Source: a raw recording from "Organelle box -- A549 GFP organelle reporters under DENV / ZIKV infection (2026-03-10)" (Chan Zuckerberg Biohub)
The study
Live human lung adenocarcinoma A549 cells, each well carrying one GFP-tagged organelle marker, were imaged in 3D every 6 hours on a spinning-disk confocal, in two uninfected wells, one with Dengue virus and one with Zika virus. With this marker there are 29 uninfected, 16 Dengue and 16 Zika fields.

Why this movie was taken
It is one uninfected control field (well A5), a reference for the infected wells. Nobody chose it for what it shows, so it may be uneventful. Left: GFP-tagged G3BP1, listed as a stress granule marker, as a maximum projection that may not span the whole cell depth; gamma 0.7, fixed contrast, brightest parts can saturate. Right: label-free phase reconstructed from brightfield, one plane. No nuclear or membrane channel is shown. There are only 4 frames, at 0, 6, 12 and 18 h after the first, so cells can move, divide or detach unseen between them. Scale 0.353 µm per pixel. No correction for bleaching, drift or focus was added. Fields of one well may overlap and are not independent replicates.

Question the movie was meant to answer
Without virus, how is G3BP1 distributed in the cells, and do its distribution, cell shape or cell number change over 18 h?

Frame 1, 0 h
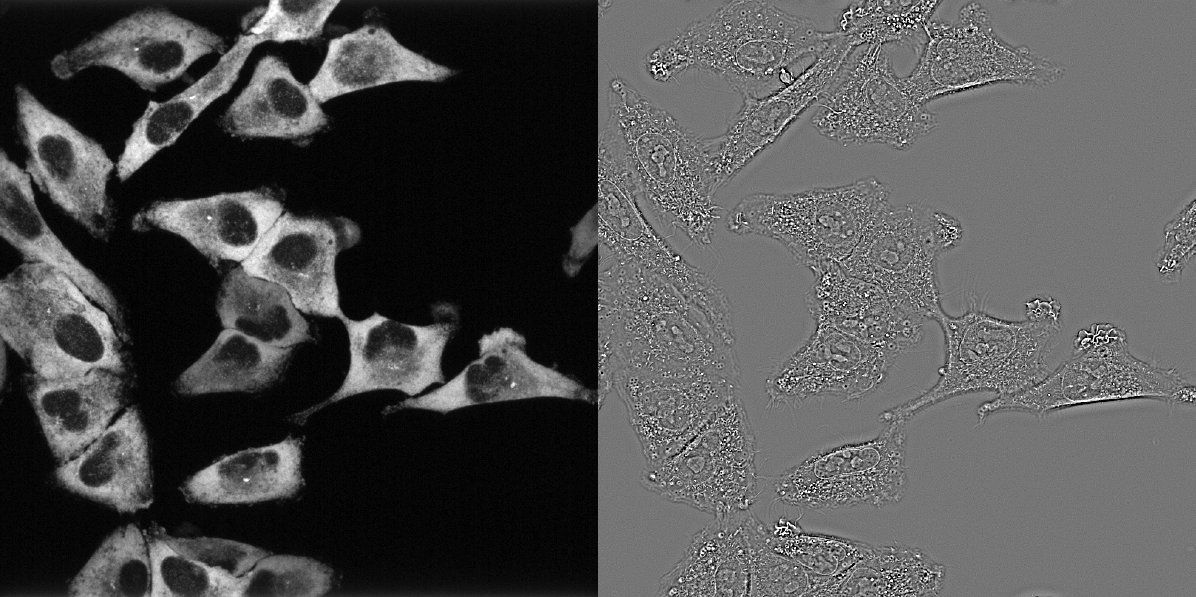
These A549 cells show no sign of a stress-granule response: G3BP1 is spread through the cytoplasm of nearly all of them and largely kept out of the nucleus, which stands out dark. G3BP1 is an RNA-binding protein. From other work, when stress stalls translation initiation, ribosomes run off mRNAs, and the exposed RNA drives G3BP1 to condense with it into several cytoplasmic granules per cell. Diffuse G3BP1 fits normal translation but does not prove it: Dengue and Zika can repress host translation while blocking the granules (PMC5225315). This virus-free well therefore asks what G3BP1 does by itself over 18 h.

Here no cell shows the many-granule pattern. A few carry one or two small bright dots, or a tight cluster of faint ones, often near the nucleus; these could be tiny condensates or tag aggregates, and the marker alone cannot say. The dimmer patch beside some nuclei is probably crowded with organelles that exclude cytosol. Signal differs between neighbours, likely through expression level or cell thickness.

Just over twenty cells, flat and attached, form loose epithelial groups with thin seams between neighbours and plenty of free substrate. Several are stretched or drawn into tails, with ruffled or blebbed protrusions at their ends, which suggests motility. Phase shows nucleoli in many nuclei. Most nuclei are oval, but about five are already notched or lobed, so irregular nuclei belong to this culture from the start. No cell is clearly rounded for mitosis.

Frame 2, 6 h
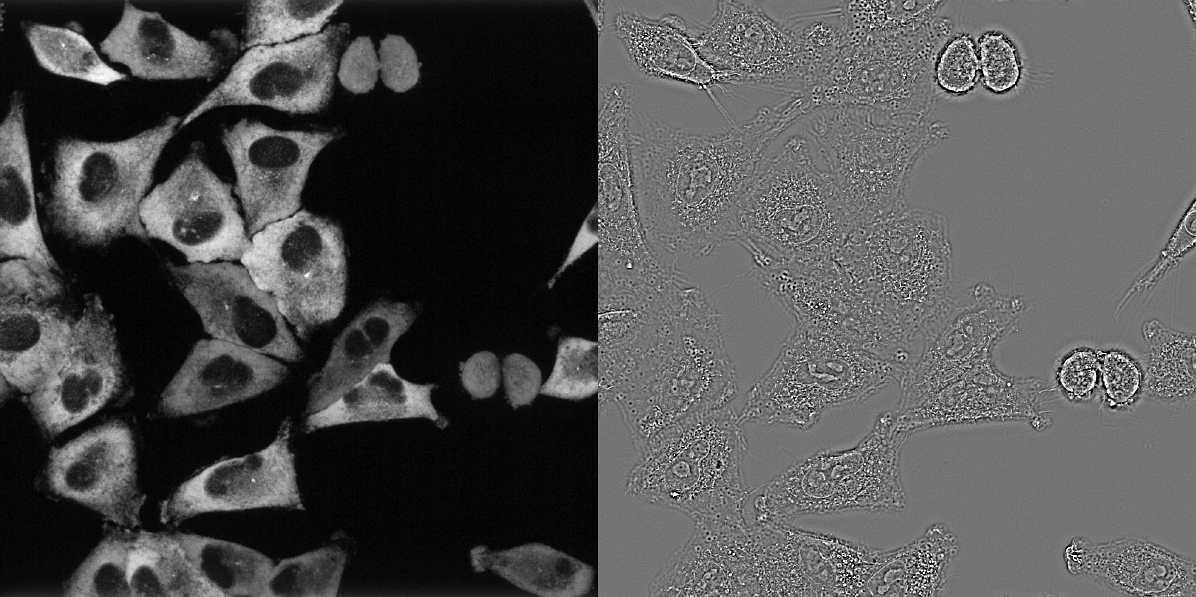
Two cells are completing division: each appears as a pair of rounded daughters pressed together, with thin retraction fibres still anchoring them to the substrate in phase. The culture is therefore cycling. The daughters have not yet re-spread, and rounding and re-spreading usually take an hour or two in cultured cells, so these divisions are probably recent. G3BP1 fills them evenly, with no dark nucleus and no granules. Nuclear envelope breakdown could have mixed the compartments, but in such tall cells, cytoplasm above or below could also hide a re-forming nucleus.

The spread cells have moved and changed shape, several tightening into a sheet with close seams, though six-hour gaps make many identities uncertain. A flat, weakly expressing cell beside the central group has two clean nuclei lying side by side with no seam between them, so it is probably binucleate, either from failed cytokinesis or from a single deeply cleft nucleus. About thirty cells are now in view, counting each daughter and those cut by the field edge. Some have appeared at the edges, so the rise mixes division with migration.

Elsewhere G3BP1 remains diffuse and cytoplasmic. The few dots cluster beside nuclei, often within the dim organelle-rich patch, and one cell has several over its nucleus. This is still not a stress-granule response.

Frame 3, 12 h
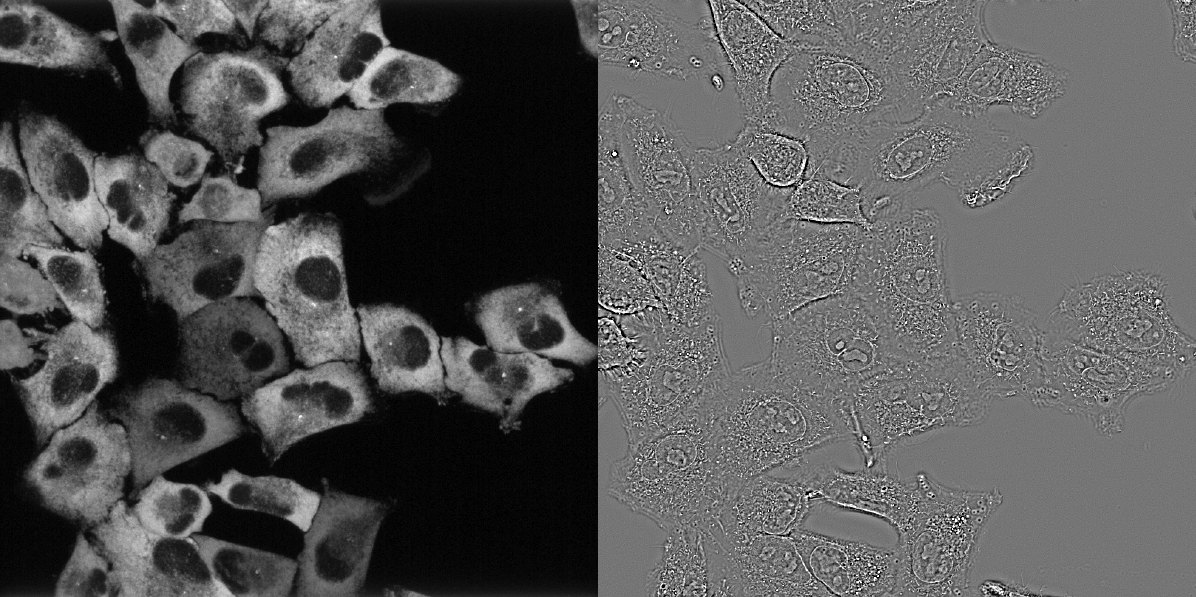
The culture keeps growing and spreading into free substrate: about thirty-five cells are now in view, including those cut by the field edge, though some may have migrated in. The rounded pairs from 6 h are gone. Where the upper pair sat, two flat, touching cells now lie almost exactly in its place and are probably its daughters, with G3BP1 excluded from their nuclei again; one nucleus is deeply cleft. Near the lower pair's place lie three flat cells. Two may be its daughters, but a spread cell already touched that pair at 6 h and is probably one of the three, so which are siblings is unclear.

Two small, thick neighbours in the upper group look like younger daughters still spreading. Their nuclei contrast only weakly with the cytoplasm, keeping about half its signal, either because G3BP1 has not been fully cleared or because cytoplasm overlies them. Two thick cells with retraction fibres at the edge of the field suggest a further division. One is evenly filled; the other holds a dark streak, probably compact chromatin or a re-forming nucleus.

One cell extends a broad lamella with a ruffled edge, where G3BP1 is faint, as expected if little cytoplasm fills it. Several cells have lobed or paired nuclei. The weakly expressing cell with two nuclei is probably the one seen at 6 h, so its paired nuclei are not a passing stage of division.

G3BP1 otherwise remains diffuse. Single dots beside nuclei recur without multiplying, arguing against a developing stress response.

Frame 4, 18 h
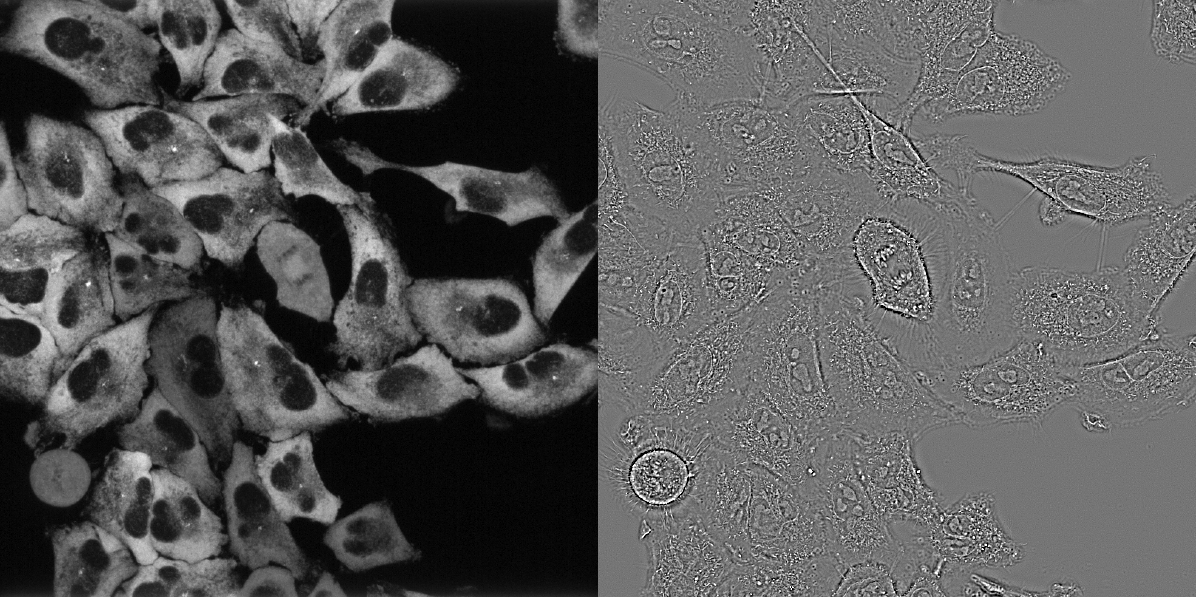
Two cells are caught in mitosis. In one, two parallel dark bars about 11 µm apart are chromosome sets that exclude G3BP1 as they separate in anaphase, and cytoplasm carrying the protein fills the gap between them. The other is a sphere about 21 µm across, ringed by retraction fibres and with a faint mottled shadow at its centre, so it is probably earlier in mitosis. G3BP1 fills both outside the chromosomes, as expected with no nuclear envelope to hold it out. The sphere must hold condensed chromosomes yet shows almost no shadow, so cytoplasm above and below can hide them in a tall cell. The even fill at 6 h may likewise come partly from overlap, not only from mixing.

At the field edge, two flat, touching cells with large, dark nuclei now occupy the places of the two thick cells of 12 h. They are probably the same pair after re-spreading, with G3BP1 excluded from their nuclei again. The two touching cells at the free edge of the upper group are also still together.

The small, thick cells of 12 h are no longer evident and have probably spread. The dim cell with paired nuclei, recognisable by its low expression, still has them, so it is probably binucleate or lobed rather than a fresh division. Lobed nuclei are common here, in roughly half the cells. A tailed cell at the free edge, perhaps the one with the lamella, suggests migration.

About forty cells now crowd the field. G3BP1 stays diffuse with the same sparse dots, so growth, division and movement over 18 h proceeded without a visible stress-granule response.

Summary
G3BP1 is an RNA-binding protein that stays dispersed in unstressed cells. From other work, it condenses with exposed mRNA into stress granules when initiation stalls. At 0 h just over twenty flat A549 cells hold it diffusely in the cytoplasm and mostly keep it out of the nucleus. By 6 h two cells are dividing: their rounded daughter pairs are evenly filled with G3BP1 and still tethered by retraction fibres. By 12 h about thirty-five cells are in view. Two flat, touching cells occupy the upper pair's place and are probably its daughters, with G3BP1 excluded from their nuclei again, while two thick cells at the field edge suggest another division. At 18 h about forty cells are in view. The edge pair has probably re-spread with dark nuclei. One cell is in anaphase, its separating chromosomes excluding G3BP1, and one is a sphere, probably in earlier mitosis. G3BP1 thus seems to follow the nuclear envelope, mixing when it breaks down and being excluded once it re-forms, though overlying cytoplasm in tall cells exaggerates the even fill. Meanwhile cells spread, move and pack together without visible stress-granule assembly.

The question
Without virus, G3BP1 is diffuse, cytoplasmic and largely absent from interphase nuclei in all four frames. Only sparse dots interrupt it, usually one or two per cell or a small cluster, and their density does not rise after 0 h. The same marker can show more: in a Zika-infected field of this dataset several cells fill with many bright dots and dot density doubles over 18 h, while two other control fields show no many-granule cells. The clearest redistribution is the even fill of rounded, dividing cells (6, 12 and 18 h). Typical brightness falls by about a sixth, and by 9 to 15% in two other control fields, which bleaching or cell shape could explain. Cells change shape through spreading, migration and mitotic rounding. Visible number rises from about 23 to about 40, counting cells cut by the edge, and covered area from 31 to 55%, through division plus probable migration into view. The movie answers clearly for distribution at the sampled times, but only partly for growth, because six-hour gaps hide lineages, losses and any brief granules. Translation itself is not measured. One field cannot represent all the controls.

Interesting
1. Dividing cells look evenly filled but are never as bright as the cytoplasm of the brightest spread cells, and the lower pair at 6 h and the sphere at 18 h are dimmer than most. The upper pair, the edge pair and the anaphase cell are about average. G3BP1 may be diluted as it enters the former nuclear volume. I am quite unsure, since expression varies and the projection may miss depth. Full 3D stacks every few minutes, with a chromatin marker and an inert fluorescent protein as control, would test this.

2. Lobed or paired nuclei are present from 0 h, in about a quarter of cells by eye, and in about half at 18 h. They are also common at 0 h in a field from a second control well, which suggests a trait of this line more than damage by the imaging. They could reflect failed cytokinesis or faulty chromosome segregation. One dim cell probably keeps two nuclei from 6 to 18 h. Their presence is fairly certain, but the increase is not. DNA and lamin labels, lineage tracking and fields imaged only once would separate these.

3. Sparse G3BP1 dots recur beside nuclei, often in the organelle-rich patch, and also in other control fields. They might be small RNA condensates, tag aggregates or protein held in lysosomes; I cannot choose between these. Co-staining endogenous G3BP1, poly(A) RNA, centrosomes and lysosomes, plus cycloheximide, an inhibitor of stress granules (PMC10824102), would help.

